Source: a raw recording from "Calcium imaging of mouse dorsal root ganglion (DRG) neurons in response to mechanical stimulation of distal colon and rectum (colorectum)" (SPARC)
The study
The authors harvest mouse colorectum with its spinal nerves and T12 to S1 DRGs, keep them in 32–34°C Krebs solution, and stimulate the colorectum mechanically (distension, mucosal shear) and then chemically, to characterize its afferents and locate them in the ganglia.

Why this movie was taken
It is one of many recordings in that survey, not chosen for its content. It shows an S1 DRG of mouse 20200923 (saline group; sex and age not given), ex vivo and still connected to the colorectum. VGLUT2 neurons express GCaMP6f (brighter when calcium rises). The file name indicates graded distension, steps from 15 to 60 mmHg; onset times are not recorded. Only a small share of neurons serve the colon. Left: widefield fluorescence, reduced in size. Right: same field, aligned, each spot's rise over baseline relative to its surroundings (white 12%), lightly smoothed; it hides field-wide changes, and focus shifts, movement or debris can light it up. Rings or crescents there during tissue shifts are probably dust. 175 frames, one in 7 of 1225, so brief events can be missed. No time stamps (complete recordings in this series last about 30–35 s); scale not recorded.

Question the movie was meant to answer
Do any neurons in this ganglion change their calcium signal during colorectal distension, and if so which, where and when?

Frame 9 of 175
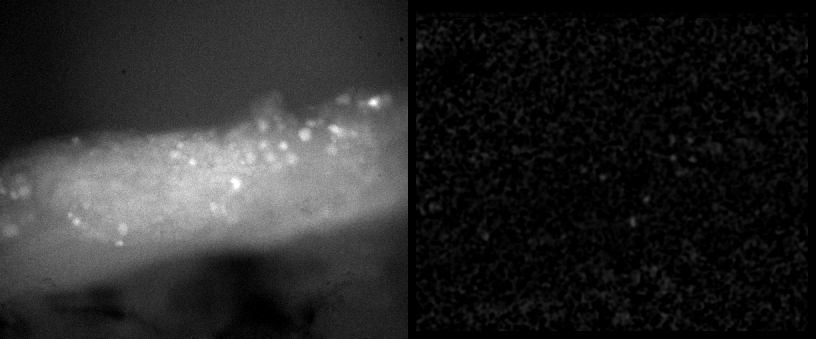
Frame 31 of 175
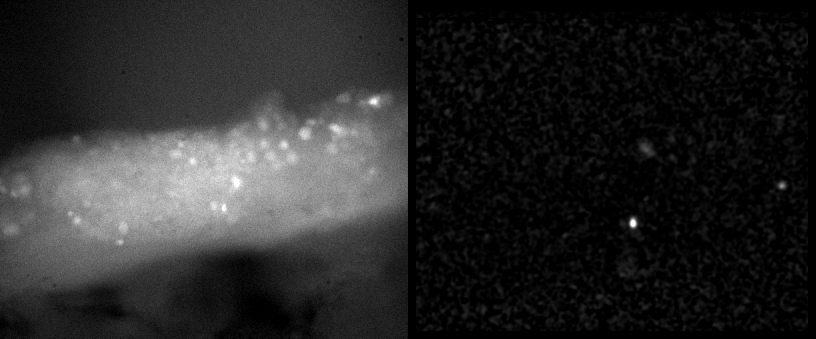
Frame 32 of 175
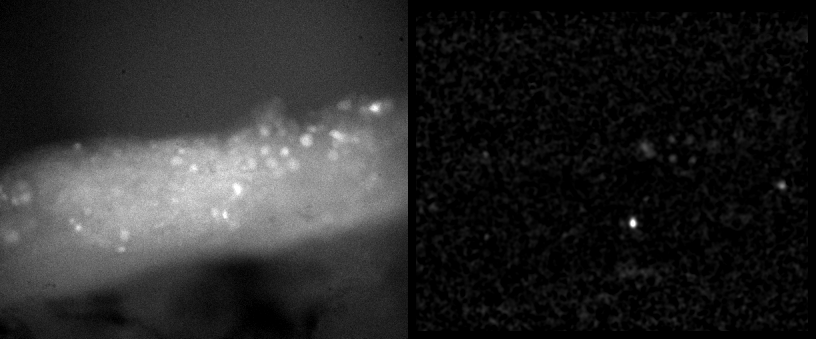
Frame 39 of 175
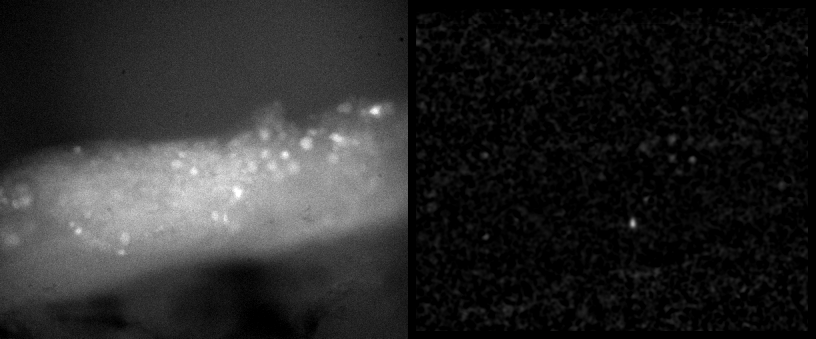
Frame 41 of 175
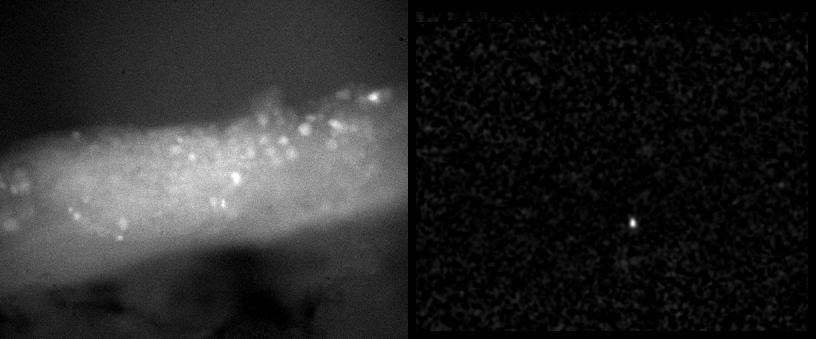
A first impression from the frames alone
The interior neuron's plateau shortens with each larger displacement. Seen: in the first hold the soma stays bright until the tissue returns (frames 10-32). In the second it wanes from about frame 58, roughly 17 sampled frames after onset. In the third it sags from about 85-89, roughly 11-15 frames after onset. In the fourth it peaks near 107 and is back at its pre-step level by 113. In holds 2-4 the decline comes while the tissue is still displaced. Known: endings adapt and spike trains can fail at the DRG T-junction. Inference: this could be accumulating adaptation, calcium-activated potassium current from leftover calcium, or stronger peripheral firing that increasingly fails to invade the soma. In that last case somatic calcium would under-report the strongest stretch.

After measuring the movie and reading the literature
A gut-sensing neuron stops holding its calcium signal
One nerve cell in one mouse ganglion held its calcium signal through the first of four tissue displacements, thought to be inflations of the colorectum, but lost part of it during every later one in both recordings, most simply because its firing adapts, although no spikes were recorded.

What is untested comes first: no pressure trace, no spikes and no change of step order, so the cause is inference and step size cannot be separated from repeat number.

What is seen: an interior neuron of one S1 ganglion brightens at each of four tissue displacements, which fit the protocol's four pressure steps (inference). In the first hold it stays bright. In every later hold it fades while the tissue stays displaced. Over two recordings that is no loss in 2 of 2 first holds and a 12-48 % loss in 6 of 6 later holds. In Lyr1 the loss grows hold by hold (-5, 12, 23, 35 %). In the main movie it goes 2, 29, 48, 35 %, so the title's "with each" is only partly right; slopes in holds 2 and 3 do not differ, and the fourth response is too small to judge.

It is not an imaging effect as a whole. Local re-registration leaves the numbers unchanged, odd and even frames agree, and steady cells stay within 0.7 points in 24 of 24 cell-holds. Clipping flatters hold 1 in the main movie, but Lyr1 is essentially unclipped. Lyr1 is a separate trial by its timing.

It is specific. Of three clear step-locked responders, only this one fades; the other two brighten or hold level within the same holds. No claim is made for the class: four movies from other animals did not test it.

The likeliest cause is adaptation of firing (about 65 %). In Lyr1 the fourth response is nearly as tall as the first but falls three times faster, so signal level alone does not explain it. Main hold 2 was already falling at its post-release rate, but in Lyr1 release still sped the fall, so calcium entry was reduced there, not ended. Late drive in hold 4 is not below hold 3, and the onset response, fairly kept in Lyr1, collapses in main. Local wall relaxation and altered calcium handling remain open. Failure of spikes to enter the soma is not excluded but is unsupported: DRG failure is described mainly above 5-10 Hz, while these afferents are said to peak near 5 Hz.

The nearest paper, the source, scores responses by pressure and warns that large transients are not quantitative. I found no report of this fading in passages read; its figures were unavailable. Rectal endings elsewhere keep up calcium discharge under held stretch. What remains new is a description of one cell, of a familiar kind.

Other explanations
1. Local relaxation of the gut wall or a pressure fall near this ending, about 15 %. Not testable: DRG displacement does not show wall tension and no pressure trace exists. Two other responders did not fall, which argues against a pressure fall felt by all endings but not a local one.

2. Changed calcium handling with steady firing, about 10 %. For: raised baseline between holds; amplitude is not a reliable activity measure. Against: decay after release does not speed up over the recording (Lyr1 -1.19, -0.92, -0.61, -0.22 per frame), though it starts from lower levels.

3. Spikes arrive but fail to enter the soma, about 6 %. Established for DRG mainly above 5-10 Hz; the source gives colorectal maxima near 5 Hz. Not testable here.

4. Artefact (focus, motion, clipping, bleaching), about 4 % as the whole cause. For: a sharpness index falls by up to 30-40 % in late holds, and clipping exaggerates hold 1 in main. Against: local re-registration leaves the losses unchanged and residual shifts are at most 0.7 px; adjacent cell flat; Lyr1 is essentially unclipped and regains nearly full height in hold 4.

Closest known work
Nearest opened: PMC7991386, the source: same preparation, indicator and stimulus; it scores presence of a response at each pressure, with no within-step decay in passages read. What is left as new is only a description: one cell whose somatic signal fades within later holds, twice.

PMC3791392 (opened in passages): mouse rectal afferent endings show maintained calcium discharge during maintained stretch. Same afferent system; recorded at endings, and maintained rather than fading.

PMC6513768 (opened in passages): earlier colorectal DRG GCaMP6f study; soma transients follow recorded spikes on dorsal-root stimulation; no report of fading in passages read.

PMC4686302 (opened in passages): model of C-fibre spike failure in the DRG needing a slow calcium-dependent potassium current; plausibility only.

PMC9847955 (opened in passages): dynamic DRG filtering of nociceptive spikes, recorded from nerve and root, not soma calcium under gut stretch.

Adaptation of mechanoreceptors is established knowledge; I did not find an openly readable paper quantifying it for this afferent under staircase distension.

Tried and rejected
Could projection, averaging or excerpting produce it? The rise panel clips and smooths, so losses were measured on the fluorescence panel. Keeping one frame in 7 cannot create a multi-frame decline: odd and even frames give the same losses (main 0.5/0.6, 6.2/6.1, 6.1/6.6, 2.4/2.1; Lyr1 -1.6/0.0, 1.9/2.6, 3.5/3.8, 5.8/5.4). It does hide single spikes. Size reduction and display contrast clip main's hold 1.

Rejected as sole cause: clipping, focus, shift, bleaching, stimulus fading felt by all endings. Lyr1 and Lyr2 as one trial on two cameras: rejected on step timing and a cell active in only one.

Responders counted: of three clear step-locked responders only this one fades. A faint spot at (238,133) is mixed (main losses -0.5, 1.9, -0.9, -0.8; Lyr1 -3.9, 1.4, 1.5, -0.2). Cell A at (170,237) shows no step-locked response in holds 1-3; its main response follows hold 4.

First registration of Lyr1 gave nearly zero shift because the deposited file is already aligned; its holds were read from its black border, and unshifted Lyr1 frames give the same losses. Threshold half-decay in late holds is distorted by residual signal, so early-minus-late loss is preferred. Searches did not find Hartung and Gold or Feng's NaV1.6 paper.

